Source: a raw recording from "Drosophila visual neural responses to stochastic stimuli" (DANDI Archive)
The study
The authors image neurons of the motion-detection circuit in the optic lobe of living fruit flies during visual stimulation. They alter ion channel expression in single cell types to ask how input timing affects the speed tuning of the direction-selective T4 and T5 cells. T4 receives excitation from Mi1 and Tm3 and inhibition from Mi4 and CT1.

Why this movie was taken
It is one of many recordings comparing control Tm3 neurons with Tm3 neurons whose channel expression was changed. This female fly overexpresses the potassium channel slowpoke in Tm3. The single grey panel is two-photon fluorescence (930 nm excitation) of GCaMP6f in Tm3, brighter when calcium rises. The clip is a 0 to 59.69 s excerpt (195 frames; raw frames 3983-4762 of 11577). Four raw frames are averaged per movie frame, about 0.31 s each, assuming the stated 13 Hz; the file header also says 3 Hz, taken to be an error. Frames are smoothed by 1 px, enlarged 2x, shown at one fixed contrast, and appear already motion-corrected, so black margins or jumps may occur. Scale, orientation and stimulus timing are not recorded. Horizontal stripes or uniform flicker are probably stray stimulus light. The clip was not chosen for its content and may be uneventful.

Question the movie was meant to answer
How does Tm3 calcium fluorescence behave over time, and where, during a visual stimulus session in a fly overexpressing slowpoke in Tm3?

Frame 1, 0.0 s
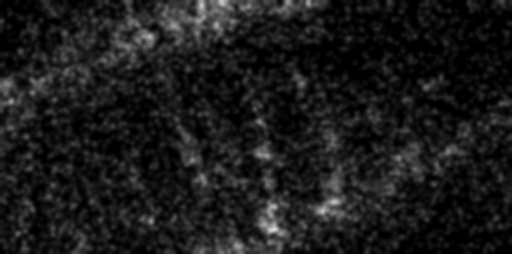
Tm3 neurons are columnar cells of the fly's ON motion pathway. From other work, each has its cell body at the outer edge of the medulla, gathers input in layers M1 and M5, much of it from the lamina cell L1, and sends an axon to M9-M10, where it excites T4 dendrites, and on into the lobula (PMC6845231, PMC5435463). L1 hyperpolarizes to brightening and so releases less glutamate, which relieves Tm3 of chloride-channel inhibition; GABA helps shape this ON selectivity (PMC6845231). Tm3 then depolarizes, calcium enters, probably through voltage-gated channels, and GCaMP6f brightens.

Slowpoke is a potassium channel opened by depolarization and calcium together. Extra copies should repolarize Tm3 sooner, probably making its calcium responses smaller or briefer and so shifting its drive to T4. This clip alone has no control.

At the start, calcium looks low in most Tm3 processes. Several neurites run roughly parallel, with beaded swellings and brighter endings in one band. I call this the deep band and its endings terminals, but the identity is a guess: it could be M9-M10 output or the outer M1 arbor. No axon is seen leaving it on the far side, as axons bound for the lobula should, and in a control fly imaged with its cell bodies in view, M1 is a similar thin, knotted band. The diffuse band across the gap is probably another Tm3 layer, perhaps M5. One frame cannot separate calcium from indicator density, so this is only a baseline.

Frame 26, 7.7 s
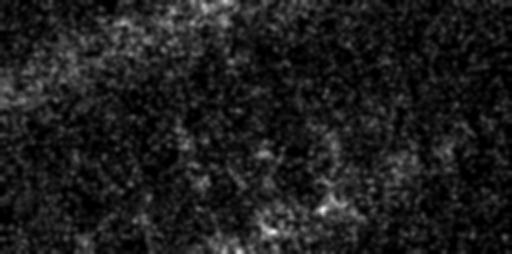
Several Tm3 terminals probably have two brief shared calcium rises here, with no lasting change. Endings across the deep band brighten at about 0.6-1.2 s and again, more strongly, at 3.1 s, when the upper swelling of one column and nearby neurites brighten too. The terminals then fade, but the endings farther along the band continue to rise and peak at 3.7 s before fading by 5.2 s. Such a delay fits retinotopic input, because each Tm3 samples a limited patch of the visual field. Decay within a second or two suits GCaMP6f, which is too slow to show whether slowpoke shortens the voltage response.

Both rises come while the empty background flickers, which is probably stray light from the stimulus; the flicker stops after about 4 s and the terminals then stay low, nearly lost at 6.5 s and only slightly brighter at 7.7 s. The rises are many times larger than the flicker, so they could be evoked by the stimulus, though one such period cannot establish it. The diffuse band dims with the terminals, so slight focus drift may also contribute to the low signal.

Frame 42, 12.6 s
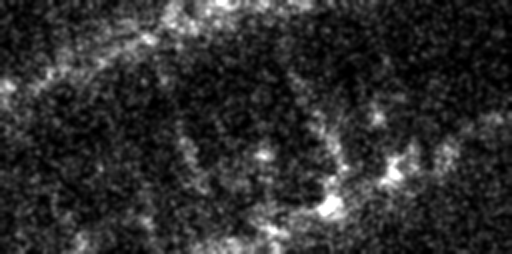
Tm3 neurons probably undergo two larger calcium rises here. The first is abrupt: two neighbouring terminals in the deep band go from faint at 8.9 s to bright at 9.2 s, then fall back by 10.2 s. The second builds in steps from 11.1 to 12.6 s. The neurite leading to the brightest terminal brightens with it both times, which suggests that depolarization spreads along the axon and opens calcium channels there as well as at the ending.

The second rise recruits more of the array. The terminal farther along the band rises little at 9.2 s but strongly at 12.6 s, when the far end and the band across the gap brighten too, while the second terminal of the first pair is no brighter than before. This argues for differing input to each column. The stray light is steady during the first rise, which it therefore cannot explain; it flickers again during the second, so a visual stimulus may be driving the wider response, and its background change is far smaller than the terminals' brightening. The band across the gap also looks sharper at 12.6 s, so focus drift may contribute. If these rises are calcium, extra slowpoke has not abolished Tm3 signalling, but any weakening cannot be judged without a control.

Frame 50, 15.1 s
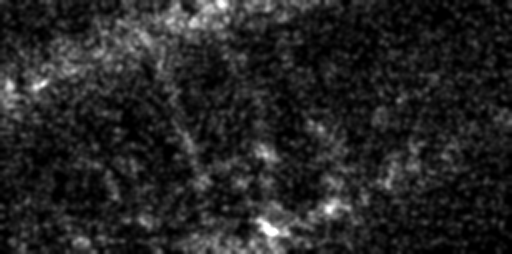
The brightest Tm3 terminal probably has another calcium rise, nearly as large as the last. It falls from its 12.6 s peak by 12.9-13.5 s, recovers with its neurite and a short side branch at 13.8-14.2 s, then fades by 15.1 s. The neurite dims before the ending, already weaker at 14.8 s while the terminal stays bright. That would fit greater calcium entry or slower clearance at the terminal than in the thin axon.

Other columns join it but leave at different times. The terminal farther along the band also recovers at 13.8 s, the diffuse band brightens with it, and this ending is faint by 14.8 s. The neighbour on the other side climbs later and is brightest at 14.8-15.1 s, when the main terminal is already falling. Changing visual drive across columns could produce this, and stray stimulus light still flickers until about 14.5 s; however, the far end of the deep band fades as a whole, so a slight tilt or focus shift may contribute.

Thin neurites now cross the dark gap toward the diffuse band, notably at 13.5 and 14.8 s. This supports the band being another Tm3 arbor layer, though their intermittent visibility may reflect focus rather than calcium.

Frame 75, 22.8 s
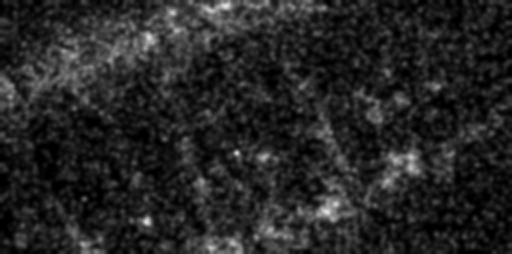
The Tm3 terminals probably stay near their low level for several seconds, then two neighbouring columns have an abrupt calcium rise. The brightest terminal is only moderate at 16.3 s and nearly lost at 19.1 s, with its neurite. Within one 0.3 s step, by 19.4 s, it flares; at 19.7 s the neighbour joins, with its upper swelling and neurite, and both have largely decayed by 20.3 s. The bright patch in the diffuse band rises and falls with them, which suggests that it holds the same cells' other arbors. The terminal farther along the band rises less. A rise this fast and brief, with the neurites included, fits depolarization of whole cells and calcium entry along them.

The stray light brightens slightly around the flare and flickers strongly from about 20 s, after being steady since about 15 s. The stimulus may therefore be resuming, but the background change is small beside the terminals' rise, so stray light alone cannot explain it.

All are low again at 21.5 s and moderately brighter at 22.8 s, with the farther ending rising too. The neurite nearly vanishes at 19.1 s and takes a straighter, longer visible course at 22.8 s, so small focus shifts probably contribute.

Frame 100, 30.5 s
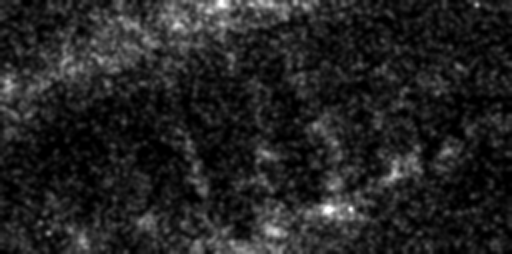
Tm3 columns probably have two calcium rises here in different groups of cells. From 23.1 to 24.0 s the brightest terminal, its neurite, the neighbour and especially the terminal farther along the band brighten together, while stray stimulus light flickers. All weaken by 25.2 s, but the neighbour remains above its quiet level and then climbs. At 26.5 s it flares, along with the swelling higher on its neurite, and the brightest terminal flares with it; they decline slowly and are faint by 28.0 s. The farther ending stays at its quiet level throughout the second rise, so these columns clearly receive separate drive.

The second rise comes with the stray light nearly steady, about two seconds after the flicker stops. A delayed response, a step of light at the end of a stimulus, or spontaneous input could cause it. The neighbour reaches its highest level so far, but the brightest terminal stays below its 12.6 and 19.7 s peaks. The bright patch in the diffuse band peaks with the flare, again suggesting that it belongs to these cells.

Focus still varies, since the neurite looks straight at 22.8 and 29.2 s but bent at 24.0, 26.5 and 30.5 s. The three bent views probably share a similar plane, yet show different columns bright, which favours column-specific calcium over focus alone.

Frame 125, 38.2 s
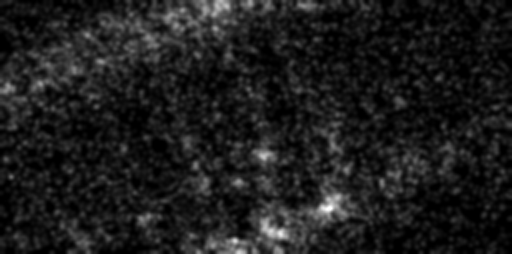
The neighbouring Tm3 column probably has its largest calcium rise of the clip so far. After a smaller rise at 36.6 s, its terminal and upper swelling flare at 37.2 s, stay bright at 37.5 s and largely decay by 37.8 s. The brightest terminal rises only modestly at 37.2 s and has already fallen at 37.5 s, while the farther ending stays at its quiet level, so the drive is centred on one column. The bright patch in the diffuse band rises too. The stray light is nearly steady, so stray light is unlikely to cause the flare, and a single dominant column argues against focus alone.

Earlier the pattern was different. From about 32 to 34.5 s the farther ending and the far end were raised, with weak background flicker, and the brightest terminal and neighbour had a modest shared rise at 33.8 s. The farther ending then fades, with a brief return at 35.4 s, and is faint by 36.9 s. Visual drive moving between columns could do this, but the whole far end fades over seconds, so slow tilt remains plausible.

The brightest terminal is fairly strong at 38.2 s with little signal in its neurite, so the two are not always coupled.

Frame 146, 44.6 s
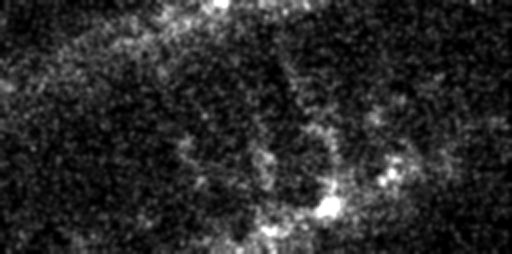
Several Tm3 columns probably have an abrupt shared calcium rise at the end of this interval. The main terminals weaken by 39.1 s, apart from small shared partial recoveries at 39.4, 41.2 and 43.1-43.4 s, and all are dim at 44.0 s. By 44.6 s the brightest terminal becomes bright enough to saturate the display, and its neurite, the neighbour and the farther ending brighten too. A brightening covering several columns' receptive fields could depolarize them together. The stray light flickers from about 40 s, so a stimulus is probably on screen. The thin neurites beyond the neighbour and the diffuse band brighten only within their usual range, and the empty background hardly changes, so stray light is unlikely to explain the rise.

The neurite again shows its bent course, as at 26.5 s, so a return to that plane may sharpen the flare. The farther ending was weak then but is bright now, which favours changing calcium. The patch in the diffuse band brightens with the terminals again, supporting its link to these cells, although shared focus could do this. The far end regained diffuse signal by 39.4 s, so its earlier fading was not a lasting tilt.

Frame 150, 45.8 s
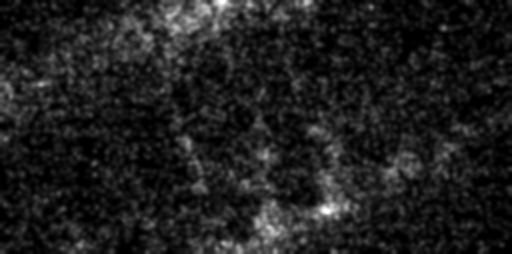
The Tm3 columns' shared calcium rise peaks at about 44.9 s and has largely decayed by 45.8 s, so it was probably a brief depolarization rather than sustained drive. At the peak, the brightest terminal's neurite lights up along its bent course into the gap, which fits depolarization spreading along the axon. The farther ending fades first, already weaker at 45.2 s and diffuse by 45.5 s. The brightest terminal stays strong through 45.5 s, then drops, while the neighbour loses its bright core after 45.2 s. Visual drive ending at different times across columns could explain this order, but so could a larger starting rise in the brightest terminal. The stray light becomes steady at about the time of the peak, so a stimulus may have just ended.

The neurite keeps its bent course during the decline, and a thin neurite beyond the neighbour becomes clearer at 45.8 s, so general focus loss is less likely than falling calcium. The patch in the diffuse band peaks at 44.9 s with the terminals and declines with them, as expected if it contains the same cells' arbors.

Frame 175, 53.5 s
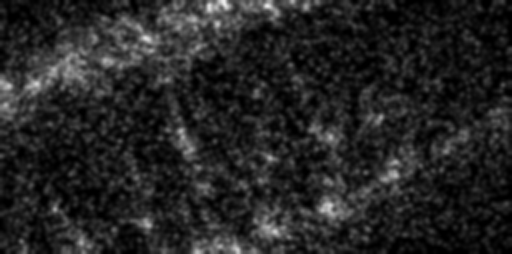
The brightest Tm3 terminal probably has a second large calcium rise soon after the shared one. From 46.8 to 47.7 s it is bright with a dip at 47.4 s, saturating the display at 47.1 s, and its short side branch and bent neurite brighten with it, but the neighbour barely changes and the farther ending brightens only modestly. This rise is therefore mostly one column's, as a local depolarization could produce. It comes while the stray light is steady, so it is not stray light, and it is not plainly tied to a flickering stimulus. The terminal stays moderately raised until 48.6 s and is low by 49.2 s; the neighbour's neurite is slightly clearer at 48.3 s, but the change is too small to show that drive moved there.

From about 50.5 s the stray light flickers again and the diffuse band brightens along much of its length, with thin neurites beyond the neighbour growing clearer, one with a bright ending at 52.3 s. The brightest terminal is lowest at 51.7-52.0 s, then joins a modest rise at 52.9 s with the farther ending and the patch in the diffuse band, fading again by 53.5 s. Calcium could be rising in many columns under visual drive, but a slight focus shift fits as well, so the terminal's dimming is not secure evidence of low drive.

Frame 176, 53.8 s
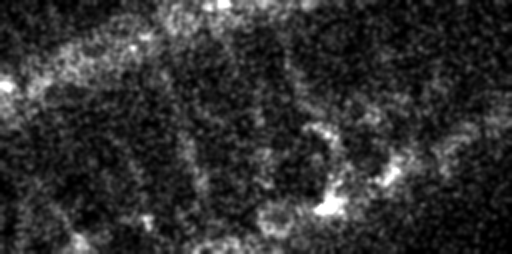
The brightest Tm3 terminal and the farther ending probably have another abrupt calcium rise, within a single 0.3 s step. The first goes from moderate to saturating, and the farther ending becomes a bright, compact streak. The stalk above the first terminal and its bent neurite brighten too, with a fainter continuation across the gap. GCaMP6f rises fast enough for this, so calcium entry along a depolarized axon would fit. The rise is unusually widespread: the far end and the diffuse band reach their highest level of the clip so far, and the thin neurites brighten. The stray light is flickering, so a stimulus may be driving many columns, although the neighbour brightens only slightly. The background change is small beside that of the terminals.

The imaging plane probably moved as well, which may account for part of the general brightening. The neighbour looks like a ring, the thin neurites beyond it show different segments, and spots in the diffuse band sharpen. The bent course also returns, as in earlier flares. However, that course was visible at 30.5 and 45.8 s with much dimmer terminals, so focus alone is unlikely to produce this brightness. The dimness just before may still have been partly focus.

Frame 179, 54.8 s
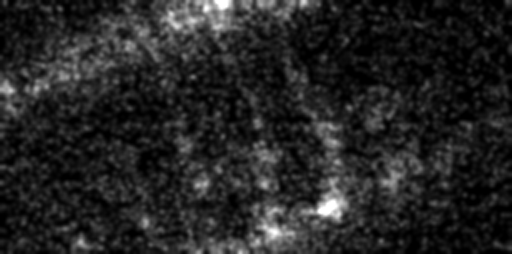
The calcium rise decays at different rates across Tm3 columns, probably ending first in the farther ending. That ending is still compact at 54.2 s but faint and diffuse by 54.5 s, while the brightest terminal stays near saturation and has only shrunk somewhat by 54.8 s. The same order followed the 44.9 s flare. Drive leaving the columns in sequence could produce it, as could a larger calcium load in the brightest terminal.

The neighbour, which hardly joined the flare, brightens along its lower edge from 54.2 s and is moderately strong by 54.8 s. Its input may arrive later, but its modest rise stays well below its own 37.2 s peak, and the stimulus timing is not recorded.

The neurite changes from a thin bent line to a broader, straighter course by 54.5 s, and the far end fades too. The plane has therefore probably shifted, which may exaggerate the farther ending's loss and the neighbour's gain.

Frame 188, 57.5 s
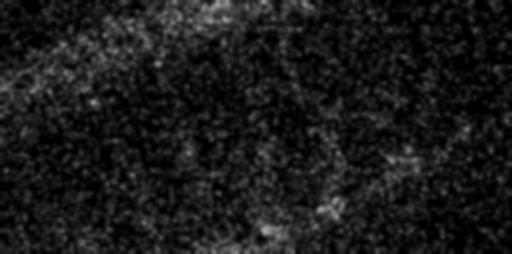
The Tm3 columns' calcium rise probably ends here, leaving the terminals near their quiet level. The brightest terminal holds its level through 55.1 s, then loses most of its signal by 55.7 s and is low at 56.0-56.6 s, as expected if calcium entry stops and the terminal clears its load. The neighbour loses its bright core by 55.4 s, so its late rise was short. The stray light is now nearly steady, so the decline may follow the end of a stimulus. A small spot in the brightest terminal at 57.2 s is gone by 57.5 s, too brief to count as renewed drive.

The farther ending brightens again at 55.1 s and is a compact streak at 55.4 s, when the neurite regains its bent course, then dims by 55.7 s. Its loss at 54.5-54.8 s may therefore have been partly focus, and my suggestion that its calcium rise ended first is not secure; a second brief rise is the alternative.

The diffuse band also dims from 55.7 s, so focus may add to the decline. A thin neurite beyond the neighbour is still clear at 56.6 s, which argues against complete loss of focus.

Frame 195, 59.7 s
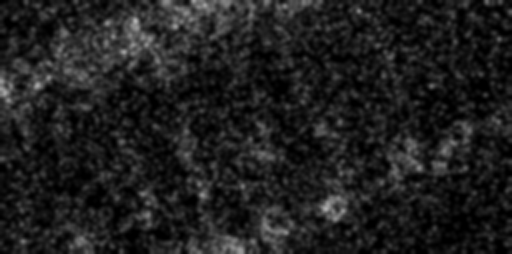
The Tm3 terminals stay near their quiet level, apart from one small shared rise that is probably calcium. At 58.5 s the brightest terminal and its neighbour both brighten modestly, along with their neurites, well short of the earlier flares. By 59.1 s the first has faded, while the neighbour keeps a bright spot and its upper swelling stands out; both are dim by 59.4 s. The farther ending does not join. The far end also brightens at 58.5 s, so focus may contribute.

At 59.7 s both terminals look like rings. In the neighbour the centre has been dimmer than the rim through most of the clip, so it is probably an anatomical hollow: a process curled round unlabelled tissue, several branches seen together, or a large organelle that excludes cytosolic GCaMP6f. In the brightest terminal the ring is brief and within noise.

The clip therefore ends with Tm3 terminals still showing brief, column-specific signals despite extra slowpoke. Whether these are smaller or shorter than normal needs matched controls and stimulus timing.

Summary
Tm3 neurons carry ON signals: brightening relieves them of L1's inhibition, they depolarize, and calcium enters, including at the medulla terminals that excite T4. Extra slowpoke should speed their repolarization. In this clip, Tm3 signal was probably low at 0.0 s, then rose briefly in several columns at 3.1-3.7, 9.2, 12.6-14.2 and 19.7 s. Columns often differed: the farther ending joined at 12.6 and 23.7 s but not at 26.5 s, when two neighbouring terminals flared, and the neighbour had its largest rise of the clip at 37.2 s. The brightest terminal peaked with the others at 44.9 s, mostly alone at 47.1 s, and with the farther ending at 53.8 s. Its neurite and a patch in the diffuse band usually brightened with it, which fits depolarization spreading through the cell. Most rises fell by half within a second, some within two, and by 59.7 s the terminals were near their quiet level. The rest of the diffuse band, probably another Tm3 arbor layer, changed less. Focus shifts probably contributed to many changes.

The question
The movie answers this partly. Tm3 fluorescence stays low and is interrupted by brief rises, strongest in a few terminals of one band and weaker in their neurites. The quiet level does not change over the minute. Stray light flickers for about the first 5 s of each 10 s and is steadier for the next 5 s, which probably marks stimulus periods. The farther ending is brighter in the flickering half of all six cycles, by about 45% of displayed brightness on average, and the diffuse band follows the same rhythm; the background itself changes by only a few per cent, so this is probably visual drive. A control fly shows the same 10 s alternation, with its Tm3 columns rising and falling together more uniformly, but one fly at another plane and contrast cannot show an effect of slowpoke. The neighbour does not follow the cycle on average, and several flares fall in the steady halves. Without recorded stimulus timing, individual rises cannot be called evoked, and changes in neurite course show that the plane also moved. The imaged layer is uncertain too: the bright band could be M9-M10 terminals or the outer M1 arbor.

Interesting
Flares at 26.5, 37.2 and 47.1 s come about two seconds after the flicker weakens or stops, strongest in one or two columns. A step of light when a stimulus ends, delayed rebound excitation, or spontaneous input could do this. Confidence is low, with three cases and inferred timing. Aligning traces to the stimulus record and mapping each receptive field would separate these.

The neighbour's ending is hollow in nearly every frame. A process curled round unlabelled tissue, or an organelle such as a mitochondrion excluding cytosolic GCaMP6f, could cause it. Confidence that the hollow is real is high; its cause is unknown, as is the scale. A membrane label with a mitochondrial marker in Tm3, or electron microscopy, would test this.

Neurite and terminal are not always coupled: the terminal was fairly strong at 38.2 s with little neurite signal, but both were bright at 53.8 s. Calcium entry may sometimes stay local to the terminal. Confidence is low, as the neurite may leave the plane. Fast volumetric imaging with a calcium-insensitive red label would test it.

